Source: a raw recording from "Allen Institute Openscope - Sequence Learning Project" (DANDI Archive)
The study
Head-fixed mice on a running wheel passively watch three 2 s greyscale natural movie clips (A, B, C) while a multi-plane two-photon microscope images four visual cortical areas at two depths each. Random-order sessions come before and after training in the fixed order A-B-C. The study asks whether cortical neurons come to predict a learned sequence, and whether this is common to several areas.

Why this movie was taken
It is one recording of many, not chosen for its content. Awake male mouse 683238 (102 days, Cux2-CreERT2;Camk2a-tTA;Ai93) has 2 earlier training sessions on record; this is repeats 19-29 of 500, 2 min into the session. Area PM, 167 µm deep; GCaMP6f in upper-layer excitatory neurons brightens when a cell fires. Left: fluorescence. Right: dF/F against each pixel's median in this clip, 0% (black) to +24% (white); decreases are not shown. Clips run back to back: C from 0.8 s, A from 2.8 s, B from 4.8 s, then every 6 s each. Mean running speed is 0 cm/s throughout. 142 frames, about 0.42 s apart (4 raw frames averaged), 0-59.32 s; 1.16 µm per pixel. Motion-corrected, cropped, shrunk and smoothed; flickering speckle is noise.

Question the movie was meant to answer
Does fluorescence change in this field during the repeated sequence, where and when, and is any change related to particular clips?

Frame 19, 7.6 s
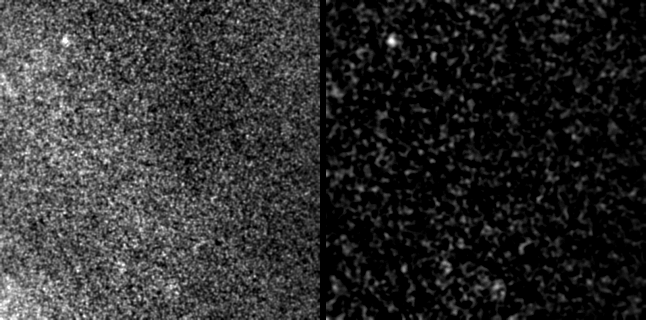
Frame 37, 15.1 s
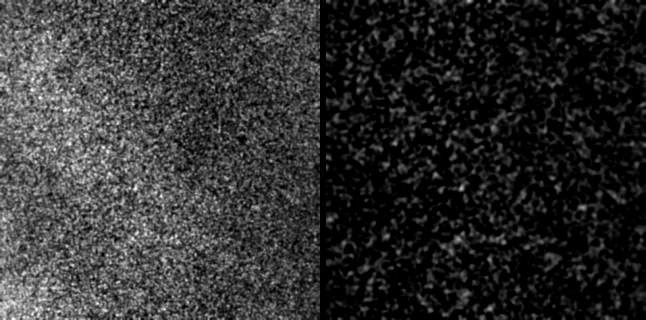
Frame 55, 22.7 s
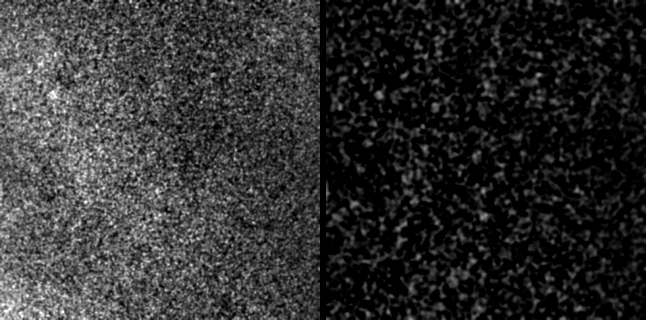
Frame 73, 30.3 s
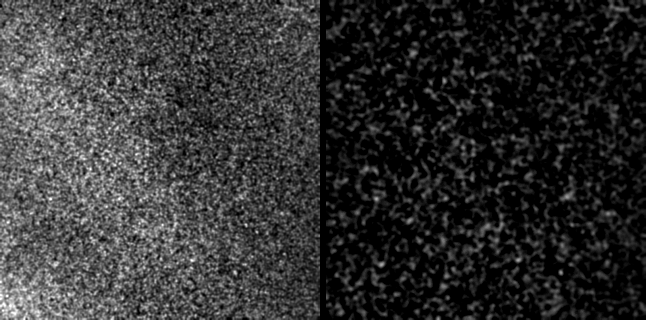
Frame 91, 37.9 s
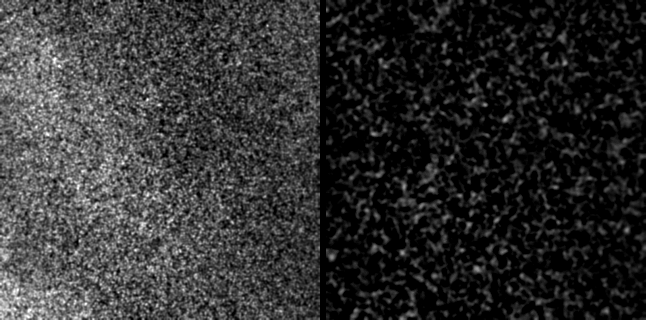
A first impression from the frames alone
One PM neuron marks the last part of clip B in every cycle of a mostly silent layer 2/3 field. The notes record activity at this place late in all ten complete late-B periods, weakly at 6.7, 36.6 and 54.7 s; the contact sheets show it clearly at 18.5 s and faintly at 6.7 s. Other sources miss many trials, so this reliability stands out. Late-B content is the simpler cause, because in the random-order recording cited in the summary the cell also fired late in B when C did not follow. A learned gain on top of content remains open. At 54.7 s the cluster is broken and lies slightly to one side of the 18.5 s peak, so that match is the weakest.

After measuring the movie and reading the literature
One visual neuron marks one moment of clip
One spot in a mouse's visual cortex, probably a single nerve cell, brightened near the end of the same short film clip in 10 of 10 showings, and in 2 of 2 showings the next day when a different clip came next, so it most likely reacts to what is on screen rather than predicting the next clip.

What cannot be settled comes first. No recording of this field before training was available, no altered B clip exists, and only two B trials in random order were seen. Whether training shaped the response is therefore untested, as is the feature that drives it.

What is seen is clean. In this upper-layer PM field one source, probably a soma, brightens late in clip B in 10 of 10 presentations, with the brightest frame of each cycle 1.55-2.08 s after B onset and peaks of 7-12% dF/F. Choosing site and phase blind in half the cycles gives the same place and time, and 9 of 9 held-out cycles peak late in B. Counts that weaken this: only 8 of 9 complete cycles pass a strict 3 SD, a small ROI leaves two events near the largest outside frame, and at 54.7 s the brightest pixels lie about 20 px away.

The decisive test is the next day's random-order movie of the same field. The ROI lands on a soma-sized source that fires in 2 of 2 B presentations, 1.62 and 1.72 s into the clip, followed by B and by A, and in 0 of 28 A, C or grey windows. It is the strongest site in the field for that pattern. Three neighbours also keep their preferred clip across days (4/9 then 9/10 A; 3/9 then 5/6 C, twice), which supports the match and shows that the field is less silent than described. C therefore need not follow. That the driver is picture content is inferred; it cannot be told from time since B onset or from a prediction released by B. I give a learned or predictive reading about 5%. The larger day-two response is not evidence for learning: some neighbours grew as much, others shrank.

Processing is an unlikely cause. Four-frame averaging and smoothing blur time to 0.42 s and space to a few pixels, and could merge a neighbour or neurite, but cannot make a clip-specific source. The ROI uses the left panel, not the dF/F display. Frame shifts, focus and brightness do not follow it. The one-minute excerpt limits it to repeats 19-29 of 500.

The claim covers one cell in one mouse. Late-B sites appear in three other fixed-order movies with up to 8/9, 6/9 and 4/9 cycles, and reliably in none of one random-order LM movie.

The record gives only the design; no source paper was found. Movie-segment tuning is near universal in AM-PM (PMC10619982), and V1 episodes keep their time over weeks with changing gain (PMC8397750). The observation is real; its explanation is ordinary.

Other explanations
(a) Anticipation of C: about 4%. For: fires just before C in a trained mouse. Against: same latency in 2 of 2 B trials not followed by C. Not excluded: a learned prediction released by B whatever follows.
(b) Response to elapsed time since any clip onset: <1%, since it does not fire late in A, C or grey. Elapsed time since B onset specifically: not separable from content.
(c) Learned gain on top of content: open. Day-2 peaks are 2-3 times larger, but neighbours also rise ((67,105) 16 to 36%, (173,287) 10 to 42%, left 11 to 31%), two are about unchanged and two fall (17 to 6%, 17 to 12%); better plane alignment or focus suffices.
(d) Motion, focus or screen light locked to B: <1%.
(e) Selection of the best site by chance: <1%; blind split halves and next day agree.
(f) Several cells or a neurite pooled: about 5%. The 54.7 s event is displaced; a spot at (142,181) co-fires on day 2 but not on day 1.
(g) Eye movement or arousal locked to late B: about 2%; running is 0, pupil not available.

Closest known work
Nearest: PMC10619982 (opened, passages): 97.1% of AM-PM broad-spiking units in head-fixed mice are tuned to segments of a repeated movie, and scrambling frame order hardly removes visual-cortical selectivity. Same: movie-segment response in PM, passive mouse. Differs: Neuropixels, one movie, no clip-order training, no cell matched across days.
PMC8397750 (opened, passages): V1 L2/3 cells fire in episodes fixed in movie time over weeks with unstable gain. Same: same moment on different days, gain differs. Differs: V1, GCaMP6s, no random clip order.
PMC10849505 (opened, passages): V1 L2/3 sequence learning; little order prediction error, ramping before the next sequence present at baseline. Differs: V1, short image elements.
PMC13496207 (search opening only, not opened): ramping argued not to be predictive.
Left as new: only one example cell in this dataset, matched across a fixed-order and a random-order day.

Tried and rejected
Screen-light leakage (brightness highest early in B, uncorrelated with the cell). Motion or focus. Amplitude trend (not significant). Learned gain between days as shown (neighbours also change). Adjacent day-2 source at (149,140): a different cell, mostly active after A onset. Spot at (142,181): day 2 only. Late-B cell in random-order LM movie: 1 of 7 B trials. My first report placed the (67,105) cell at late A to early C; it prefers early A. One motion script failed and was rewritten.

